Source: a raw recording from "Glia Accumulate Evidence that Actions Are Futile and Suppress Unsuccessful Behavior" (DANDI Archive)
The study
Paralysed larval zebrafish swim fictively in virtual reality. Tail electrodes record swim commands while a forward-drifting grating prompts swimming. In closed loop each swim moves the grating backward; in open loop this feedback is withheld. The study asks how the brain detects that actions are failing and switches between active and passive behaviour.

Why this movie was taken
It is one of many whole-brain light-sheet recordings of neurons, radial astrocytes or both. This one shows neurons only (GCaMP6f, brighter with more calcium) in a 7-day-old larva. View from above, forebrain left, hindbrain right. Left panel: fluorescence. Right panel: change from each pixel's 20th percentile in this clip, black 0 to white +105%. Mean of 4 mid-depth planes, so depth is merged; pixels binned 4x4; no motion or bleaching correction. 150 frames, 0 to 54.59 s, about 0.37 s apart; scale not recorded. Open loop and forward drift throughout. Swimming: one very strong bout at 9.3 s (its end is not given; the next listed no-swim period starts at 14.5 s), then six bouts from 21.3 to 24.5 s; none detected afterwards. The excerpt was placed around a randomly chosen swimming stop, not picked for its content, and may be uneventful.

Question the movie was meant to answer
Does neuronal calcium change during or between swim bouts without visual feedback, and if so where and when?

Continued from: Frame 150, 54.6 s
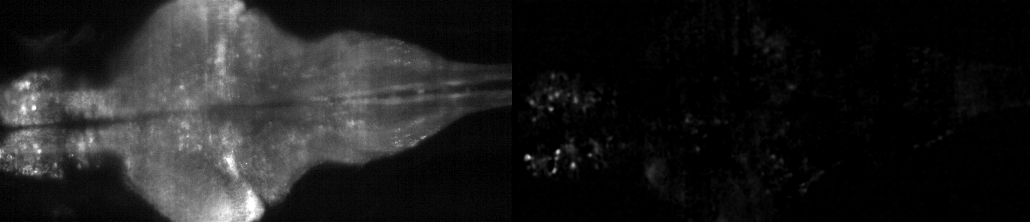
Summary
In larval zebrafish generally, forward drift drives midbrain and hindbrain premotor neurons, which command the spinal cord. Here open loop withheld the visual result of each swim, and GCaMP6f reported the neuronal side only.

The hindbrain began partly active and quieted by 7 s. After the strong bout at 9.3 s, which probably lasted until about 14.5 s, caudal hindbrain and medial midbrain neurons brightened slowly, then accelerated at 12.5 to 13.2 s as a medial row and a lateral cluster, mainly on one side, became prominent. Neuropil and tracts dimmed by 15.4 s, but these cells faded over several more seconds.

When swimming resumed, both caudal columns fired within a frame or two (21.2 to 22.0 s), dipped at 22.3 s, fired again at 23.4 to 23.8 s and ended with a weak command at 24.5 s. Medial midbrain signal built up more gradually. Lateral bands of the rostral hindbrain did the opposite, falling on both sides with the strong bout and with the later surges, and rebounding at 15.0 and 24.2 to 26.4 s. Swim-related calcium then drained, mostly by 31 to 33 s, and the caudal columns stayed quiet to 54.6 s despite constant drift. Forebrain ensembles kept changing independently, probably spontaneously.

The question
Yes, in the main: neuronal calcium clearly changes during and between bouts without visual feedback. During swimming, caudal hindbrain and medial midbrain rise (after 9.3 s; columns at 21.6 to 22.0 and 23.4 to 23.8 s), while the lateral rostral bands fall. Between bouts, compact cells outlast neuropil (15.4, 25.6 s), probably through slow calcium clearance with possible residual firing; the lateral bands stay raised for about 5 s, and forebrain activity continues (41.0 to 54.6 s). The brain does not shift sideways during the band changes, so movement is a weak explanation, though depth shifts are not excluded.

The movie cannot show that missing feedback causes any of this, because it has no matched closed-loop comparison. The bands are the only group that rises as swimming stops, but they fade while the pause continues, their identity is unknown, and astrocytes are unlabelled. Single-bout responses are only partly resolved.

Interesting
First, the lateral bands mirror swimming: about a tenth of their fluorescence is lost as the strong bout starts, and they overshoot when it ends. They could include swim-suppressing lateral medulla neurons (PMC12265949, PMC12889612) or lateral-line input silenced by a copy of the swim command (PMC6947483). Fairly sure of the pattern, which also appears in two other larvae of this dataset; unsure of identity. Test with single planes, a calcium-insensitive reference, GABAergic labelling and lateral-line ablation. Brief bilateral dips after 40 s, with faint tract brightening, might be undetected motor attempts.

Second, the 0 s pattern closely resembles that at about 17.6 s, including the row, cluster and bands. The clip may open in the aftermath of an earlier strong bout, so the starting activity would not be rest. Fairly likely; earlier recordings from this fish would settle it.

Third, the strong bout and the later series differ mainly in timing and weighting. Columns and the medial row join in both, but the strong bout builds over seconds and favours a one-sided row and lateral cluster, whereas the series fires matched columns within a frame. Struggle-like or turning effort versus forward swimming is possible. Moderately sure of the difference, unsure of its meaning. Test by aligning many bouts to left and right tail recordings, then ablating each group.

